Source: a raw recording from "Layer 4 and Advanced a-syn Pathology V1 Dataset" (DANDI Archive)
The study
Alpha-synuclein preformed fibrils, which seed Lewy-like aggregates, were injected into mouse primary visual cortex (V1), and neuronal calcium was imaged there in living mice, 3-6 months later for layer 4 and 11-13 months later for advanced pathology.

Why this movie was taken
It is one of many recordings collected to follow activity after injection, and was not chosen for what it shows. Live Scnn1a-Cre:GCaMP8s mouse 1273, V1, 5 months after injection; the file does not say whether it got fibrils or was a control. The run is labelled DG, read as drifting gratings; stimulus times are not stored. Two-photon imaging of GCaMP8s, targeted mainly to layer 4 excitatory neurons, which brightens when they fire and does not label aggregates. Left: fluorescence, fixed contrast. Right: same field, rise above each pixel's 30th percentile in this clip, 0% (black) to +63% (white); fine speckle is noise, embossed edges are tissue motion. Excerpt of raw frames 633-1232 of 1500, taken at 10 Hz, 4 averaged per frame (0.4 s), 0 to 59.6 s; rigidly aligned and smoothed, bleaching not corrected. Scale not recorded; the view may be rotated or mirrored.

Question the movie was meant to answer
Which cells or regions, if any, change in calcium signal during the run, when, and do they change together or separately?

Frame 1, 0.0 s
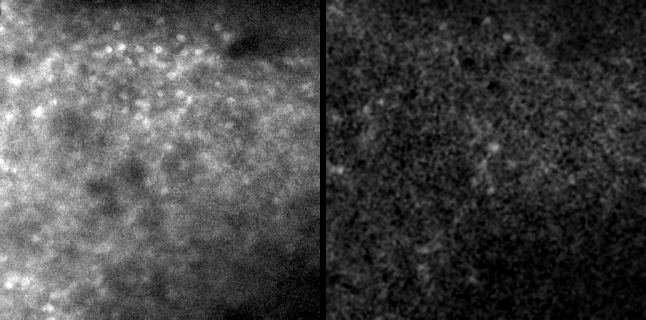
Layer 4 excitatory neurons of mouse V1 receive the main visual drive from the thalamus and pass it to other layers, exciting each other locally while inhibitory neurons, mostly unlabelled here, limit their firing. When one fires, calcium enters through voltage-gated channels and GCaMP8s brightens within a fraction of a second, then fades more slowly, so each 0.4 s frame pools a burst rather than resolving single spikes. Known V1 responses to drifting gratings depend on orientation and direction, so different cells should light up at different times, while arousal or running can shift many together. In this project, seeded alpha-synuclein might disturb that balance, as striatal seeding did in mouse somatosensory cortex (PMC8643497), but this mouse's treatment is unknown and aggregates are not labelled.

Small round profiles, probably cell bodies, crowd one part of the field amid a diffuse glow from dendrites, axons and out-of-focus cells; the dark gaps are probably blood vessels or their shadows. Steady brightness there reflects expression and resting calcium as much as firing. At this moment few neurons are active: one compact spot near the centre is modestly above its baseline, with a faint strand leading from it toward a weaker spot, perhaps an active soma with a dendrite or neighbouring neuropil. A cell at one edge is raised about as much. The rest of the field is only mildly and evenly raised, by about 10%, which could be weak neuropil activity.

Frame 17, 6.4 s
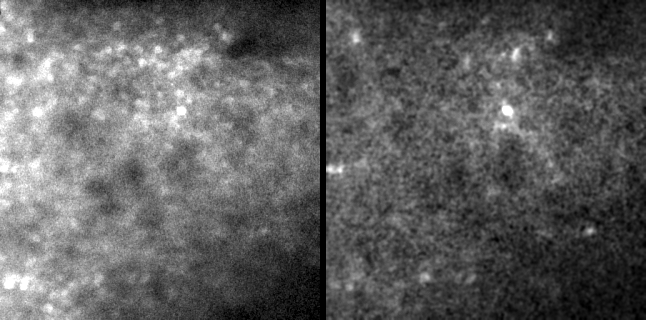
Layer 4 neurons here fire mostly separately, across two shared rises, before a stronger local burst arrives. The weakly raised soma near the centre is back near baseline by 1.2 s, as expected after a brief burst. A first diffuse rise of 10 to 14% holds from 1.2 to 4.0 s. During it a lower-field cell is strongest from 2.0 to 2.8 s; it brightens again from about 5.2 s. At one edge, the cell raised since the start is joined by a neighbour by about 2.0 s, and the pair stays raised through 6.4 s. GCaMP8s signal decays too fast for one burst to explain that (half-decay about 0.2 s in flies, PMC10060165), so these cells probably keep firing. They are at their clearest as the surrounding field dips at 4.4 s, so their signal is their own.

By 6.4 s a soma in the crowded cell region exceeds the display range, with nearby patches raised, perhaps its dendrites or neighbours, and a few distant cells active. A second diffuse rise, reaching about 20%, has built since 5.2 s and may reflect shared neuropil input, from a grating or arousal. The contrast of inactive somata increases with it, so defocus is an unlikely cause.

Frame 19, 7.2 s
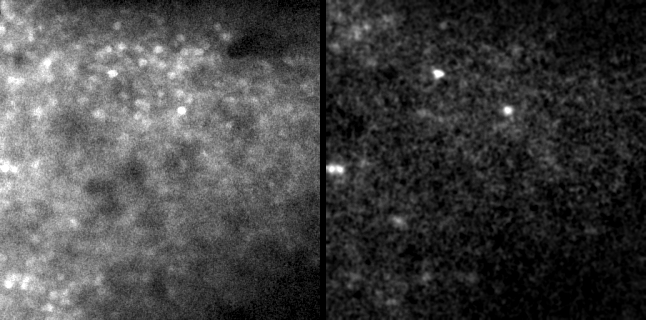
Individual layer 4 neurons outlast the field-wide rise, so their firing is separable from it. A second soma in the crowded cell region goes from near baseline at 6.4 s to beyond the display range at 6.8 s, a fast onset that fits a strong burst, and stays bright at 7.2 s. The soma that fired first is still bright and the edge pair is stronger again, while a distant cell active at 6.4 s fades by 6.8 s. Another, weaker spot in the lower field stands out by 7.2 s. These staggered onsets suggest different inputs or tuning, though without stimulus times that is a guess.

The diffuse rise persists at 6.8 s and collapses by 7.2 s. Shared neuropil input could end this quickly with GCaMP8s. The somata stand out more only against the darker field: the contrast of inactive ones actually falls along with it, the opposite of what regaining focus would produce. The patches beside the first soma fade with the field, so they may be surrounding neuropil rather than its own dendrites.

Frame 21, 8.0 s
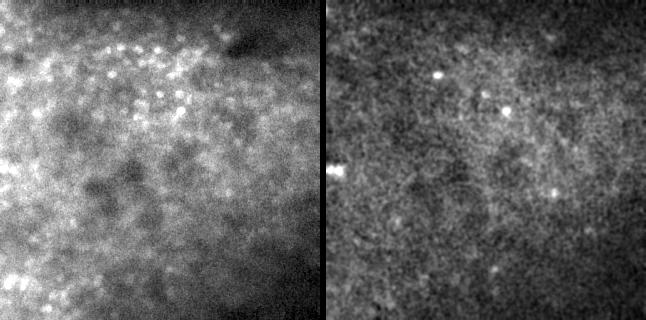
Layer 4 activity goes from a few persistently active cells to a second field-wide rise with new cells joining. Through 7.6 s the two bright somata in the crowded region and the edge pair stay raised, slightly weaker, while the surrounding neuropil is quiet. By 8.0 s the diffuse signal has jumped within one frame, most strongly from the crowded cells toward the side away from the edge pair. A soma between the two bright ones and a more distant cell also appear, while the lower-field cell keeps most of its own rise but is harder to see in the brighter neuropil. This recruitment on top of cells that simply carry on fits separate drives beneath a shared input, possibly a new grating or an arousal change.

The bright somata shift slightly together at 8.0 s, so tissue movement accompanies the rise and could contribute to it. However, the crowded somata remain distinct and inactive ones gain contrast, so defocus is a weak explanation here. The central soma's apparent recovery may partly be added neuropil signal rather than a fresh burst.

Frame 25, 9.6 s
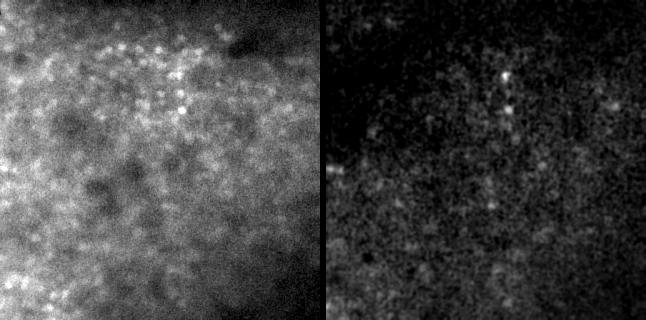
Layer 4 activity passes to many other neurons as the shared rise peaks and drains away. The diffuse signal is strongest at 8.4 s, spreading toward the edge pair's side, then falls stepwise to a very dim field by 9.6 s. It is uneven, brighter through the crowded region than beside it, and somata stay distinct throughout, so falling neuropil activity plus GCaMP8s decay fits better than a focus shift, although some movement cannot be excluded.

Within this decline, one of the two bright somata in the crowded region has lost about half its signal by 8.8 s and is nearly gone by 9.6 s, while the other weakens but outlasts the shared signal. A third crowded-region soma, already rising at 8.4 s, is strong by 8.8 s and is fading slightly at 9.6 s. Around it many scattered cells come on at 8.4 to 8.8 s, the widest recruitment so far, and mostly fade within two or three frames. The edge pair finally dims at 9.6 s after more than seven seconds.

Such turnover probably reflects different tuning or a changed stimulus, with local excitation and inhibition shaping each burst.

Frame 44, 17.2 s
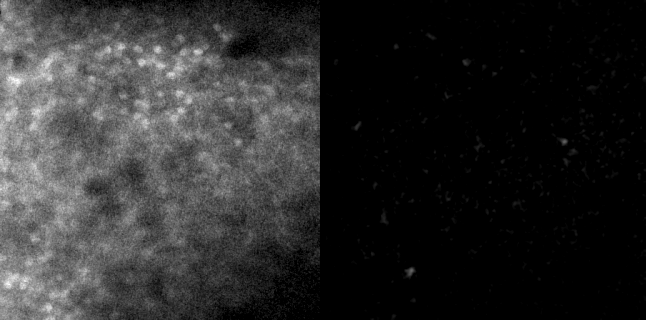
Layer 4 activity falls nearly silent, then resumes in a new set of neurons. The two somata that were bright at 9.6 s fade through 10.8 s and are near baseline by 12.0 s, when only faint traces of the edge pair remain. By 13.6 s the diffuse signal has risen across the field with almost no cell standing out. Distinct cells follow by 14.8 s: one in the crowded region, one on the side away from the edge pair, and a weaker one in the lower field. The first two have weakened by 16.0 s while the lower one strengthens, so this group also does not fire in step.

By 17.2 s the shared signal has collapsed, leaving the lower cell and the one away from the edge pair as the clearest remnants. A new grating could recruit differently tuned cells in this way, but arousal could also contribute. The rise is longer and more even than the earlier ones, and its fall reaches almost everywhere between 16.0 and 16.8 s. That is too quick for blood-volume change, since blood signals in awake mouse cortex lag firing by about 2 s and spread over about 3 s (PMC9235295), but neuropil activity and an instrument-wide brightness change both remain possible.

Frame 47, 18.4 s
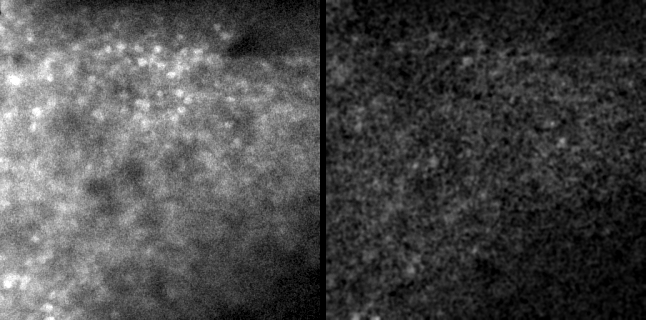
Layer 4 goes from near silence into another shared rise, this time with few strongly active individual cells. The diffuse signal begins weakly at 17.6 s, mainly away from the crowded somata, covers most of the field by 18.0 s and is slightly stronger at 18.4 s. The lower-field cell that had outlasted the previous rise keeps much the same signal above its surroundings, so it probably goes on firing at a low rate. By 18.4 s a few other spots stand out modestly: the cell on the far side of the crowded region that was still raised at 17.2 s, the crowded-region soma active at 14.8 s, a close pair beside the dark gaps, and some at the lower margin. The earlier trio is therefore weakly active again.

Low-level neuropil input, from a grating or arousal, could raise the field while driving few cells to burst. Inactive somata gain contrast as the field rises, which argues against defocus. However, the vessel-like gap brightens by a similar fraction to the tissue, so out-of-focus light or a change in excitation or detection could make up part of the rise.

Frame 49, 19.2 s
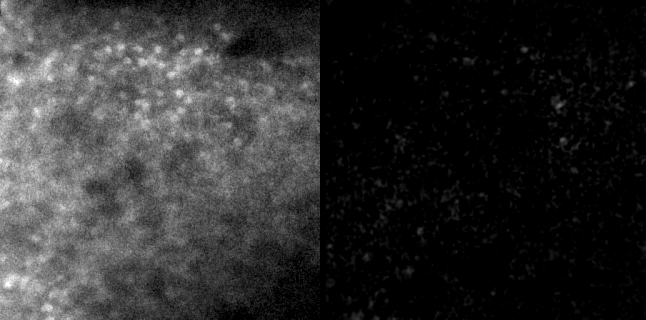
Layer 4 returns to near silence as the shared rise drains away within about 0.8 s, without having recruited any strongly firing cell. The diffuse signal is already much weaker at 18.8 s and almost gone at 19.2 s, a pace compatible with neuropil activity stopping and GCaMP8s calcium signals decaying. The close pair beside the dark gaps fades with it, so that pair probably fired only briefly, or mostly carried surrounding neuropil signal. On the far side of the crowded region, one spot stays faintly raised and another is weakly visible near it, perhaps from low-rate firing, though both are close to the noise.

The crowded somata remain distinct while the signal collapses, and the outline of the vessel-like gap varies no more than it does in quiet frames. Nothing here points to a focus shift. The fall is also too fast for a blood-volume change, though the gap dims along with the tissue, so an instrument-wide brightness change remains possible.

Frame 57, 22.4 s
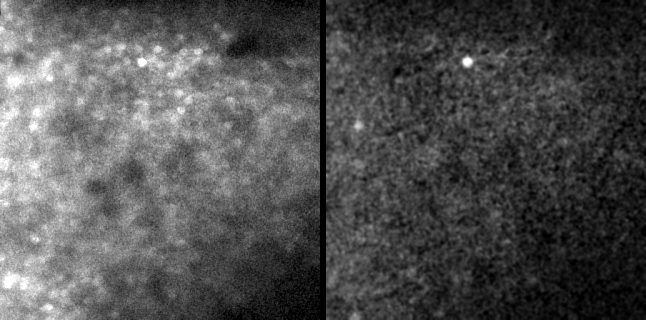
A small group of layer 4 neurons fires on the side away from the vessel-like gap, before a single strong burst arrives in the crowded region with a new shared rise. The group emerges as the diffuse signal faintly returns from 19.6 s, and several of its cells are clear by 20.4 s. They weaken but outlast the neuropil, which is nearly silent by 21.2 s.

At 22.0 s the diffuse signal returns across most of the field, and one crowded-region soma appears, exceeding the display range by 22.4 s. It is the crowded-region soma that fired at 14.8 s and was weakly raised at 18.4 s, now much stronger, perhaps because its preferred stimulus has returned. One cell of the earlier group strengthens again, probably from renewed firing, while its strongest partner fades into the background. Neighbours thus part ways under the same shared input, as differing tuning or local inhibition could produce.

The contrast of inactive somata is almost unchanged from 22.0 to 22.4 s, so there is little sign of defocus, and focus could not readily explain one compact soma brightening so strongly.

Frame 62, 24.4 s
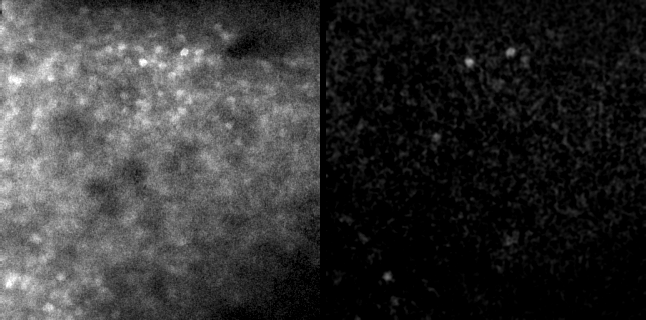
Layer 4 firing narrows again to a few cells, then passes toward another crowded-region neuron. The soma that burst at 22.4 s stays beyond or near the display range through 24.0 s, then weakens clearly by 24.4 s. That suggests firing continued into the shared rise and then slowed or stopped, leaving residual calcium to clear.

The diffuse signal peaks near 22.8 s and collapses by 23.2 s, revealing a strong lower-margin cell and a weaker mid-field one. Both outlast it and fade gradually, while the cell that had strengthened at 22.0–22.4 s is lost by 24.4 s. A second crowded-region soma, nearer the vessel-like gap, is faint at 23.6 s and builds to a clear spot by 24.4 s as the neuropil falls nearly silent, so its firing does not depend on a concurrent field-wide rise.

Different tuning or local inhibition could separate these cells. The diffuse signal's partial return at 23.6 s may be renewed neuropil input, though this is too small a change to tell from movement.

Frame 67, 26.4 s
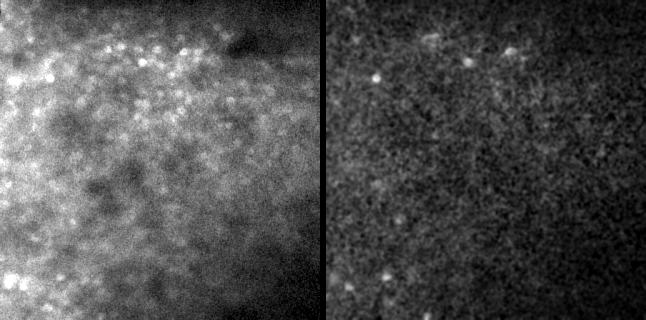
Layer 4 adds a newly firing neuron on the side away from the vessel-like gap, while the shared signal flickers beneath it. The soma goes from weak at 25.2 s to bright at 25.6 s, a fast onset that fits a burst. It stays visible through a field-wide dip at 26.0 s and is bright again at 26.4 s, so the shared rise does not explain its signal.

The two crowded-region somata also have signal of their own. Both dim as the field falls almost silent at 24.8 s, the one nearer the gap nearly to baseline, but that one is clear again by 25.2 s when the field is still weak. It keeps about the same height above its surroundings through 26.4 s, including the 26.0 s dip, which points to renewed firing. The other stays raised throughout and strengthens modestly by 26.4 s.

The field rises by 25.6 s, drops at 26.0 s and returns at 26.4 s, when cells at the lower margin and in the corner opposite the gap also appear. Swings this broad and quick may combine neuropil input with small tissue movements.

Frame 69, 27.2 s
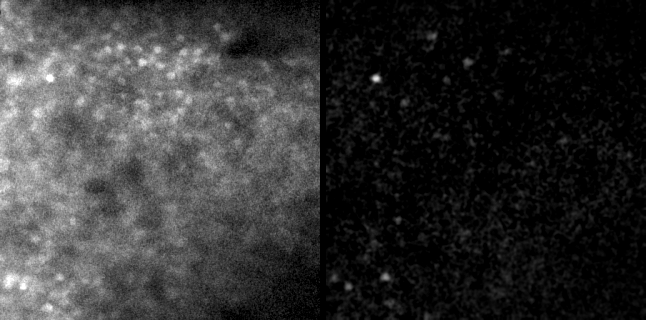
Layer 4 drops back to near silence around one neuron that keeps firing. The soma that came on at 25.6 s, on the side away from the vessel-like gap, brightens further at 26.8 s while the shared signal falls, and is still strong at 27.2 s when the field is almost at baseline. A rise against the falling field points to added spikes in that cell rather than neuropil, and its slight weakening by 27.2 s could be slower firing or the field's own drop.

The crowded-region somata decline instead. The one nearer the gap is almost lost by 27.2 s and the other is weak. Each loses height above its immediate surroundings as well as the shared signal, as expected if firing has slowed and calcium is clearing. Two lower-field cells outlast the drop weakly, perhaps as residual calcium, while a spot at the lower edge is weak by 26.8 s and nearly gone by 27.2 s. Somata remain distinct throughout, so gross defocus is unlikely to explain the fall.

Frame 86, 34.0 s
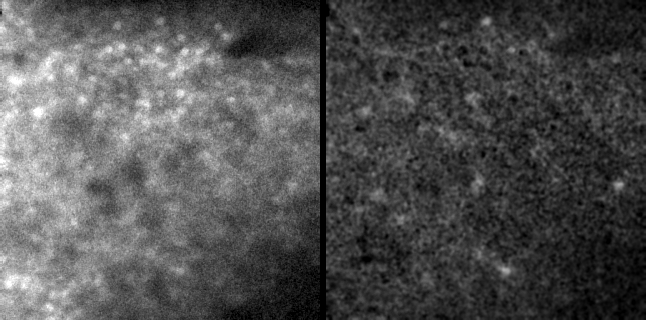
Layer 4 firing passes from one sustained neuron to a loose chain of cells running from the crowded region toward mid-field, joined by a strong burst nearer the vessel-like gap. The soma that outlasted the last drop lingers weakly for about two seconds from 28.0 s, longer than indicator decay alone would allow, so it probably keeps firing at a low rate. At 30.0 s a modest shared rise returns, and the crowded-region soma of 22.4 s fires again briefly. One cell in the chain, faint from 28.0 s, is clearly bright by 30.4 s, along with a lower-field cell. By 32.0 s its neighbours have strengthened, and the gap-ward soma that fired at 24.4 to 26.4 s bursts again, strongest at 32.0 to 32.4 s as the field falls to near silence. This group is staggered too, perhaps through different tuning.

Several of these cells stay visible at 32.8 s, when even background speckle vanishes, so their signal is not simply the field's. By 34.0 s a broad rise has buried most of them, and two other cells stand out at the far edge and lower field. The dark rims on crowded somata then fit a small sideways tissue shift, but inactive somata lose no contrast, so defocus is unlikely to drive the broad rise.

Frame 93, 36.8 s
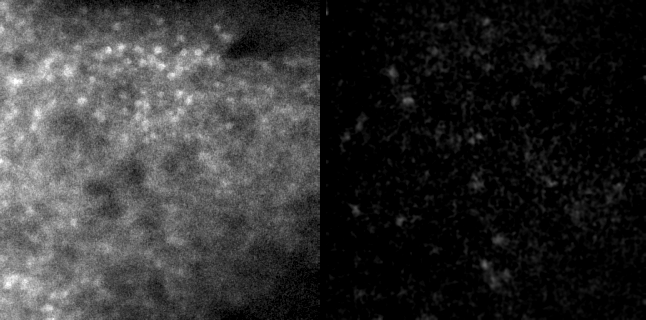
Layer 4 goes from another broad recruitment to near silence, with a second, smaller group firing on the way down. At 34.4 s the shared signal strengthens and many cells stand out together, though fewer than at 8.4 to 8.8 s: several in what is probably the earlier chain, one on the far side of the crowded region, one just beyond the vessel-like gap and some lower down. The cell beyond the gap has lost about half its rise by 34.8 s, while a chain soma brightens further as the field falls, which points to continued firing of its own.

Between 35.2 and 36.0 s that soma's neighbour and a cluster near the edge come on against a falling field, so they join late, perhaps through different tuning. All fade by 36.8 s, leaving traces that fit residual calcium.

Inactive somata gain contrast at the 34.4 s peak, so defocus cannot readily explain this burst. Shared visual drive or arousal reaching both neuropil and many somata is the likelier reading.

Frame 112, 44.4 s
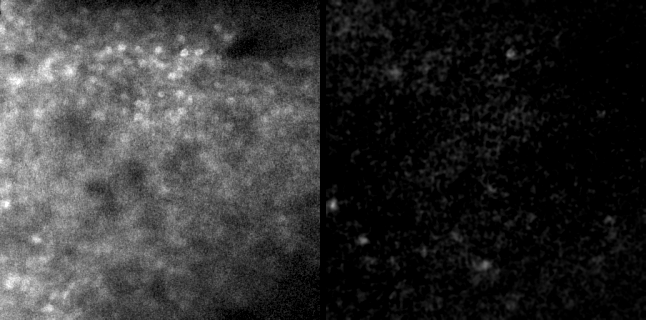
Layer 4 firing passes from one crowded-region soma to a pair near the field edge, across two brief shared rises. That soma, a trace at 36.8 s, is clear during the even rise at 38.0 s. It stays bright at 39.2 s in an almost silent field, so it probably kept firing, then weakens by 40.8 s.

A lower-field cell appears weakly at 39.2 s, before the second rise, and is much brighter at 42.0 s, when an edge cell is also bright. Both outlast the collapse at 43.2 s, the edge cell more strongly, and remain raised at 44.4 s, as continued firing or residual calcium would allow. A mid-field cell at 43.2 s is weaker by 44.4 s, when a gap-side soma and a lower-field spot emerge. That spot overlaps a cluster active at 36.8 s, so one of its cells has probably fired again, perhaps to a recurring stimulus. The new patchy glow through the crowded region could be local neuropil input. The two even rises begin and end within a frame or two, too fast for blood-volume change, so they are more probably neuropil activity or an instrument-wide brightness change.

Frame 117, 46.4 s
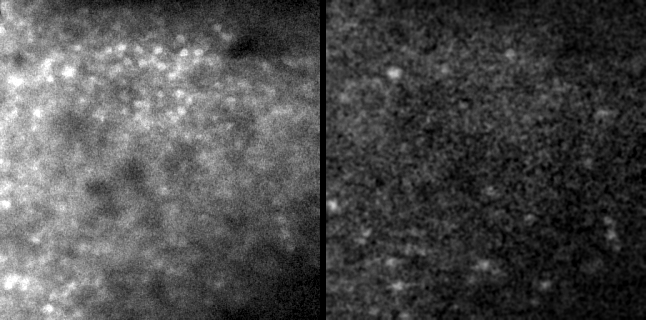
Layer 4 firing returns to the crowded-region soma active at 38 to 40 s, or its immediate neighbour, and adds a cluster near the margin opposite the bright edge cell, before a shared rise brings several lower-field cells into view. The soma, only a faint patch at 44.4 s, is compact and clear by 45.2 s, and the cluster emerges from 44.8 s. Both dim but survive the near-silent field at 46.0 s, so residual calcium or continued low-rate firing must support them. The soma is brightest at 46.4 s, by more than its surroundings rise, which suggests a fresh burst on top of the shared signal.

Meanwhile the gap-side soma is weak by 44.8 s and the lower-field cell fades into the background by 45.2 s, whereas the edge cell persists. Differing tuning could explain this handover. The 46.4 s rise spans nearly the whole field in one frame while inactive somata gain contrast, so neuropil input is plausible and defocus is not, and the onset is too abrupt for blood volume. The several new lower-margin spots may partly be shared signal.

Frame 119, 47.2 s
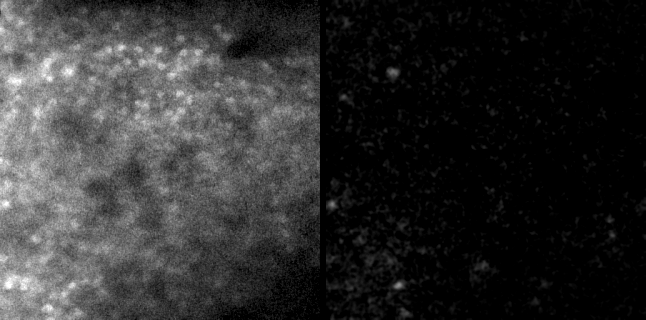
Layer 4 falls back to near silence as the shared rise drains away within 0.8 s, leaving a few cells with signal of their own. One lower-field cell holds or brightens slightly at 46.8 s while the field drops steeply, which suggests added spikes, and it remains one of the clearest cells at 47.2 s. The crowded-region soma fades in steps but outlasts the field, as residual calcium would after its burst slows or stops.

The edge cell weakens to a similar degree, and the cluster at the opposite margin shrinks to traces. Most of the other lower-field spots are lost or very faint by 47.2 s, supporting the view that shared signal inflated them. A patchy glow lingers around the surviving lower-field cell while the rest of the field is almost dark, so some local neuropil activity may persist there.

The decline most simply reflects falling input followed by calcium clearance. The tissue barely moves and the pattern of inactive somata is preserved, so a focus or tissue shift has little support here.

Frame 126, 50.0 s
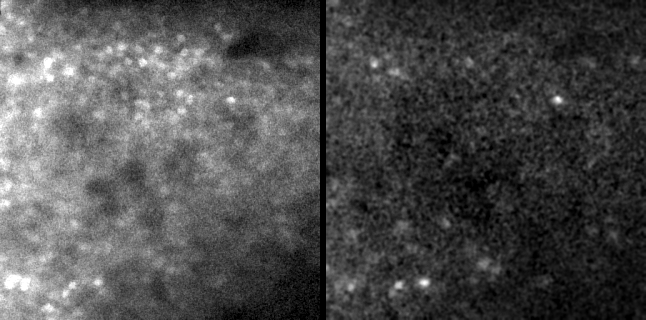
Layer 4 activity passes from a brief lower-field and margin group to a sustained soma on the far side of the crowded region, then back to neighbouring lower-field cells. As the shared signal returns, a margin soma and several lower-field cells strengthen together by 48.0 s. Most are weaker by 48.8 s, as a short burst followed by calcium clearance would allow.

The far-side soma, a different cell from the gap-side one of 44.4 s, is clear at 48.8 s and brightens by 49.2 s while the field falls, so it probably fires on its own drive, and it stays bright to 50.0 s. Near the lower-field cell that survived 47.2 s, a partner comes on strongly by 49.6 s and soon outshines it, close to the lower-field cell active at 2 s. A second crowded-region soma appears at 50.0 s beside the one fading since 46.4 s, which brightens slightly again.

At 48.8 s the shared signal has drained from the crowded region but lingers mid-field, perhaps reflecting local neuropil input, although uneven tissue movement could look similar.

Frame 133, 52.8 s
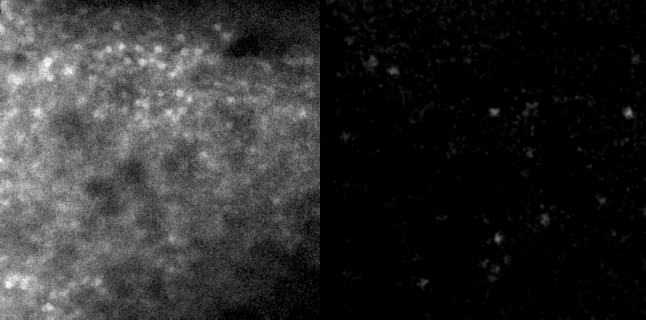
Layer 4 firing passes from the far-side soma and lower-field pair to a crowded-region neuron that has fired several times before, then to a scattered group from the field edge to the lower field. As the shared signal drops at 50.4 s, the earlier cells weaken but survive. The crowded-region soma, faint at 50.0 s, is clear by 50.8 s and stays so at 51.2 s while the far-side soma fades, so its burst does not need a strong field-wide rise. It is the same cell that fired at 14.8 s, from 22 to 26 s and at 30.0 s, which fits a preferred stimulus that recurs.

By 52.0 s diffuse signal covers the field and that soma has sunk into it. At 52.4 s, as the shared signal starts to fall, another crowded-region soma, an edge cell and several mid- and lower-field cells stand out nearly together. This could be common drive to similarly tuned cells, perhaps from a new grating.

They persist weakly at 52.8 s, consistent with residual calcium, in an almost silent field. So abrupt and even a drop fits neuropil activity ending or an instrument-wide brightness change, and is too fast for blood volume.

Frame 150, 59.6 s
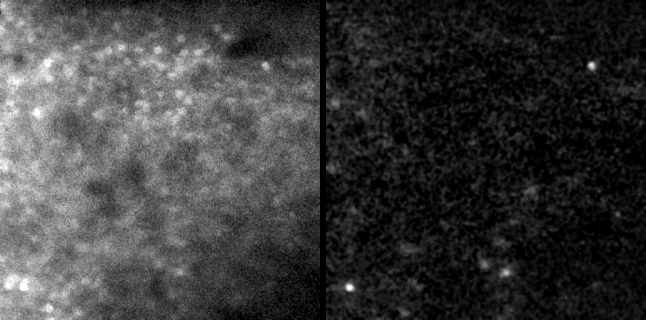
Layer 4 firing passes from the fading scattered group to a sustained soma in the lower corner opposite the edge cell, then adds a soma beside the vessel-like gap. The 52.8 s group is almost gone by 54.0 s, as calcium clears. The corner soma is raised from 54.4 s, still visible in the near-silent field at 55.2 s and weak by 56.0 s. It then bursts to about the display limit within one frame at 56.8 s, with the shared rise, and stays there at 57.2 s as the field collapses. It remains very bright to 59.6 s while the similarly bright cell next to it changes little, so its burst is its own and probably continues.

A cell at the edge and several lower-field cells join at 56.4 to 56.8 s and outlast the collapse; one lower-field cell strengthens again with the shared rise at 58.4 s and stays raised. The gap-side soma, briefly raised at 14.8 s, comes on within one frame at 58.8 s, without any matching step in the field, so its drive is probably separate.

Across the clip, cells mostly fire separately beneath shared rises whose neural share remains uncertain, and nothing here can be attributed to alpha-synuclein.

